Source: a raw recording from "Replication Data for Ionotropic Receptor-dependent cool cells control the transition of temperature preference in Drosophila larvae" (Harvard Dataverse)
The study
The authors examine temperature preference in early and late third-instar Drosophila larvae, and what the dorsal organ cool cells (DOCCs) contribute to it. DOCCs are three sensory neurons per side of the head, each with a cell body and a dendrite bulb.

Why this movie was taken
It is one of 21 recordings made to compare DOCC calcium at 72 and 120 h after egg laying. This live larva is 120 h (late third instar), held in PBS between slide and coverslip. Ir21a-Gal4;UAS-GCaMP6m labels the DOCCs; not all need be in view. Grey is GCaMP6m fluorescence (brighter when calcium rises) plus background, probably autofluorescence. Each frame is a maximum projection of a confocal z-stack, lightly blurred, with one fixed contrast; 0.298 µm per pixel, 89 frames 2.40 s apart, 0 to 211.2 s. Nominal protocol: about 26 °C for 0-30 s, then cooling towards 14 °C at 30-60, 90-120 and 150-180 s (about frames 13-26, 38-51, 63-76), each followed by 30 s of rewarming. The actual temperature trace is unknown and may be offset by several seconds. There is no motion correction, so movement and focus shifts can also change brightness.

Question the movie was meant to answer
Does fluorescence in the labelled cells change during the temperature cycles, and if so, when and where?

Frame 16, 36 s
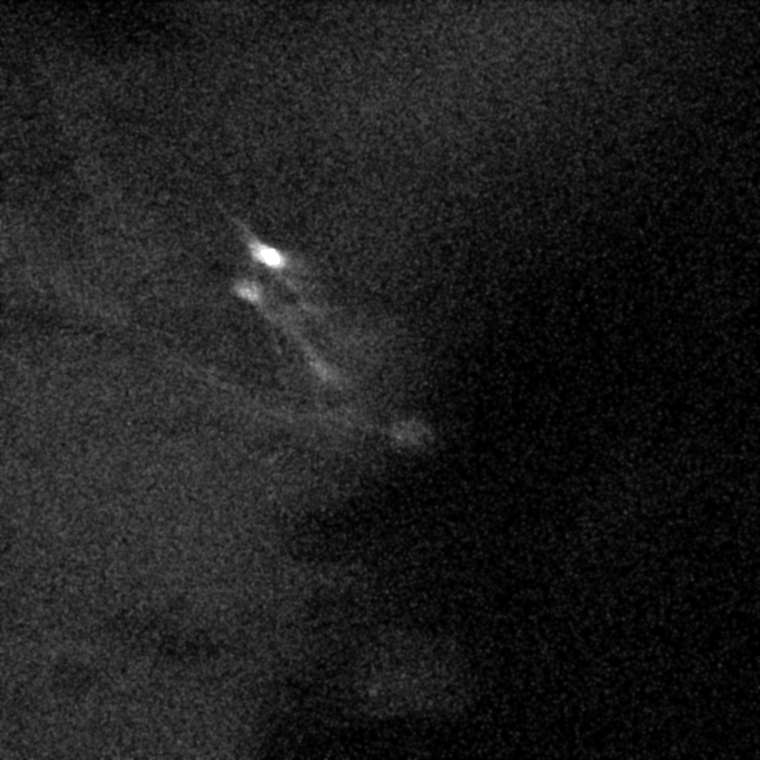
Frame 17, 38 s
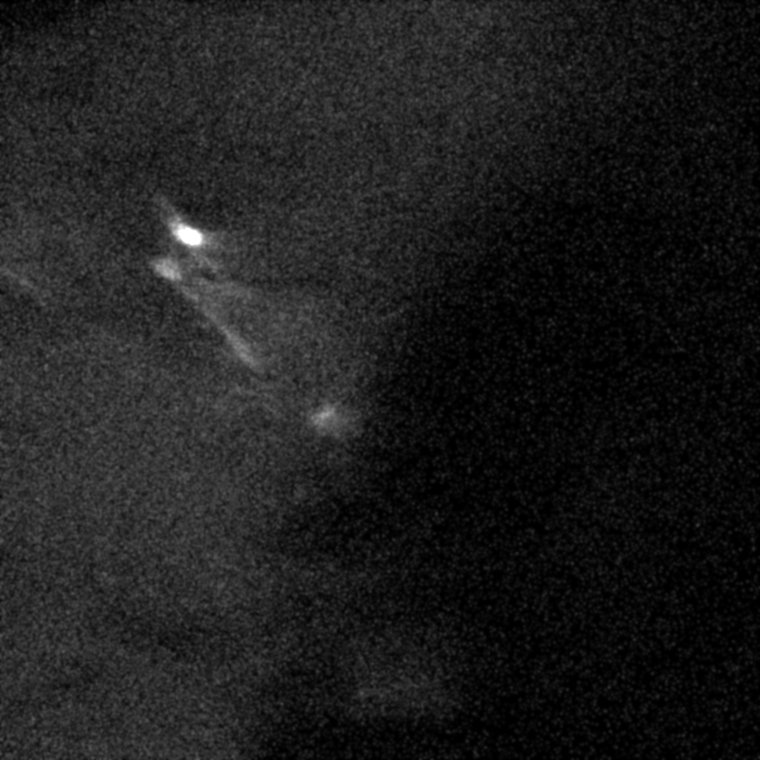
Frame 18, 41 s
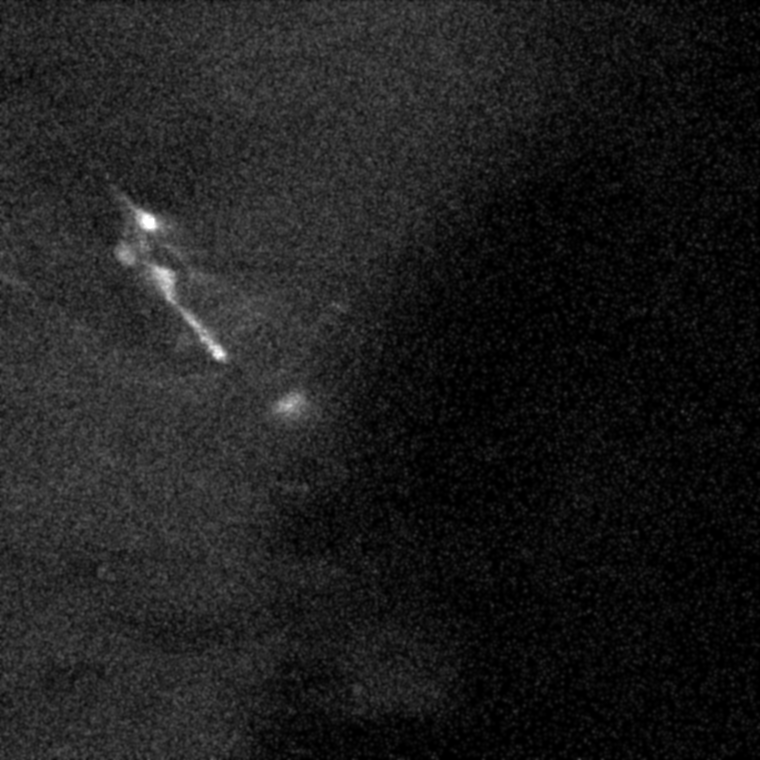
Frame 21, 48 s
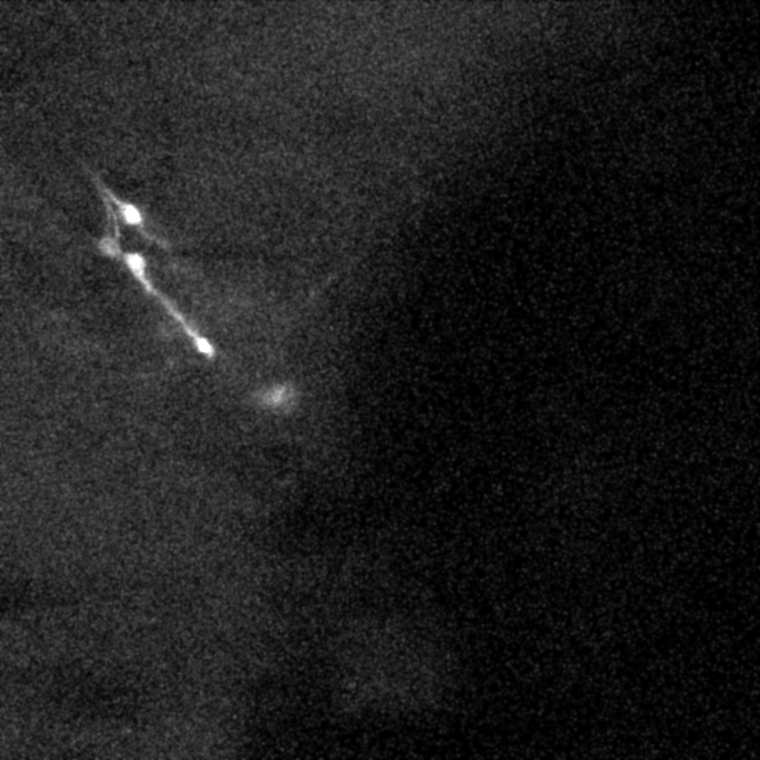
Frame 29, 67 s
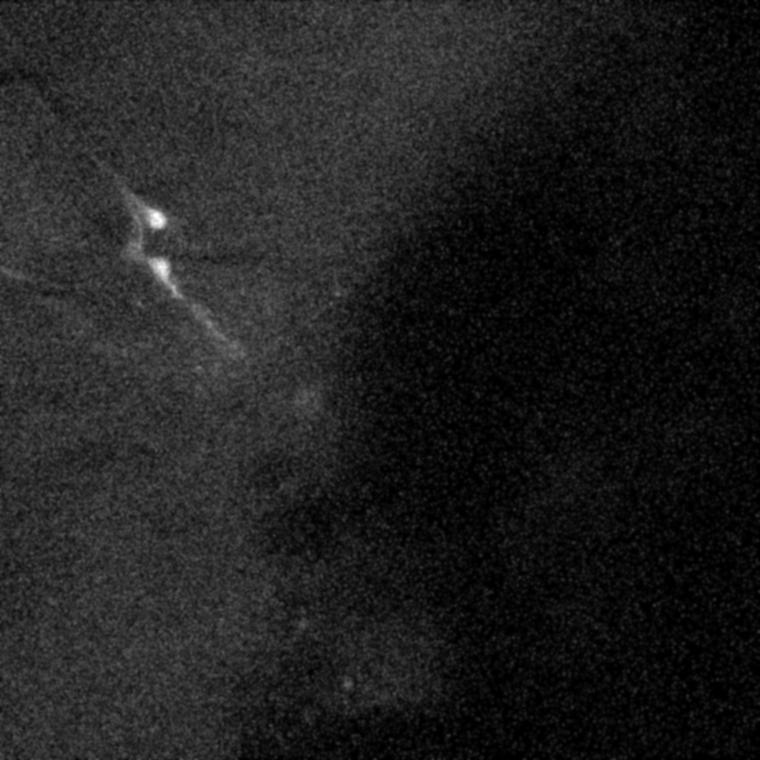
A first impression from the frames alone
The third cell is last on and last off, and its two lags change in opposite directions. Seen: it rises after the pair in each cycle, by up to about 10 s in cycle 1 (blurred by movement), about 3-5 s in cycle 2 and about one frame in cycle 3. It falls after them by about 1, 4 and 5 s. Known: a slower B-type cell that needs a colder temperature during a ramp has been described. Inference: late switch-on fits a colder threshold, but late switch-off does not, because such a cell should turn off first on warming. This suggests slower kinetics, hysteresis or slower calcium clearance. The changing lags suggest that the pair's timing shifts more than the third cell's.

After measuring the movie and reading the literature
Third cool-sensing cell starts last and stops last
In a fly larva's trio of cool-sensing neurons, the front-most cell lights up after the other two on cooling and fades after them on rewarming; the late start matches a known slower cell type, while the cause of the late stop is untested.

What cannot be tested comes first: there is no temperature trace, voltage signal or raw z-stack here, so every cause below is inference. One part of the finding also came out against: the two lags do not reliably change in opposite directions.

Each side of the larval head has three cool-sensing neurons. In this 120 h larva two brighten together on cooling and the third, most anterior cell follows, then fades last, in 3 of 3 cycles. The on-lag is about 10.3, 3.4 and 2.3 s. The off-lag is 1.5, 5.3 and 4.6 s against the brightest cell, but 11.0, 7.4 and 4.8 s against the dim one. The long first on-lag is real: in frame 14, which is sharp, the pair has more than tripled and the third cell is at baseline.

A second 120 h larva, with all three somata and bulbs resolved, repeats last-on and last-off in 3 of 3 cycles, with a shrinking on-lag but no trend in off-lag. Two 72 h larvae show a late third cell by image; their off-order is unresolved in one and looks reversed in the other. Two movies could not be scored. So late-on holds in 4 of 4 scorable larvae, and late-off in 2, both at 120 h.

The late start is known biology: later work from the same laboratory describes two quick A-type cells and one slower, most anterior B-type cell, with cited activation near 32 and 26 C. At the 26 C hold cell 1 already has a raised baseline, which may be why it answers first cooling at once. Against nominal time the pair's onset slides by about 12 s and the third cell's by about 4-5 s.

The late stop is less expected, because a cell needing colder temperature should stop first on warming if one threshold served both directions. The third cell holds its plateau while cell 1 falls, then decays no more slowly in this movie, though slightly more slowly in one cycle of the second larva. I favour early shut-down of direction-sensitive A cells over slow clearance, without excluding it.

Could projection have produced it? These are maximum projections with real focus shifts on rewarming, the third cell even brightens then, and one bulb fades before its soma. Cell 1's fitted width stays constant while it dims in frames 51-55, which argues against defocus, but not against loss at the stack edge; the same test was too noisy in the second larva. Clipping would only shorten the off-lag.

The source paper pools cells and gives no order in passages read. Klein et al. 2015 could not be opened, so absence in print is not established.

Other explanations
1) Thermal focus shift or edge of the z-stack (about 0.25 for late-off; about 0.1 for late-on). For: a distal blob brightens before the neurons (frames 37-39) and dims on rewarming; third cell brightens on rewarming as the pair falls (main 195 to 214 at frames 50-52, 175 to 215 at 75-77); other5 somata dip and recover at frames 27-30; other4 bulbs are bright mainly on rewarming. Against: tested by fitting soma widths. In main, cell 1's fitted width stays 6.7-7.6 px at frames 51-55 while its amplitude falls 289 to 173; third cell 7.4-7.9 px. Cell 1 reads 8.8 at frame 56, and dim-frame fits are unreliable. In other3 the fits are too noisy to decide. Loss at the stack edge without blur is not excluded.
2) Slower calcium clearance or high calcium load in the third cell (about 0.2). For: other3 cycle 1 decay is slightly slower. Against: other cycles in both larvae are not. A prolonged plateau from indicator saturation remains possible.
3) Saturation of the pair (about 0.05). Clipping would shorten the measured off-lag; other3 somata are not near full scale.
4) Movement blur in main cycle 1 (about 0.05). Sharp frame 14 argues against it, and other3 has a similar lag.
5) Cell 2's dendrite crossing the third soma can only add early signal and shorten the on-lag.

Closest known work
PMC11459462 (opened), nearest: same laboratory, Gal4 and imaging; two A-type and one B-type DOCC, B most anterior, A typically quicker, the two A together; cites Klein et al. 2015 for activation near 32 C (A) and 26 C (B). Same: late-on anterior cell. Left as new: order on rewarming, cycle-dependent on-lag, and 120 h animals; not described in passages read.
Klein et al. 2015 (PMC4299240): tried, not in the open collection, not read; it may plot the off phase.
Hernandez-Nunez et al. 2021: not found, not read.
PMC9701816 (opened): passages returned do not describe A/B timing.
PMC10641456 (opened): sine-wave stimulation of larval cool cells; no A/B off-order in passages returned.
PMC4851551: abstract only.

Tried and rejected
The 'opposite directions' claim: rejected, because off-lag rises against cell 1 but shrinks against cell 2 in main and has no trend in other3. Slower clearance: not supported in main. Template tracking failed through frames 14-17 and was replaced by hand-seeded peaks. Automatic tracking in other5 swapped somata, so its numbers were not used for order; images used. other3 cycle 2 automatic baseline began during the rise; raw values used. Main bulb and other3 bulb onset not used for timing because focus may set them. Soma-width focus test: informative in main, inconclusive in other3.

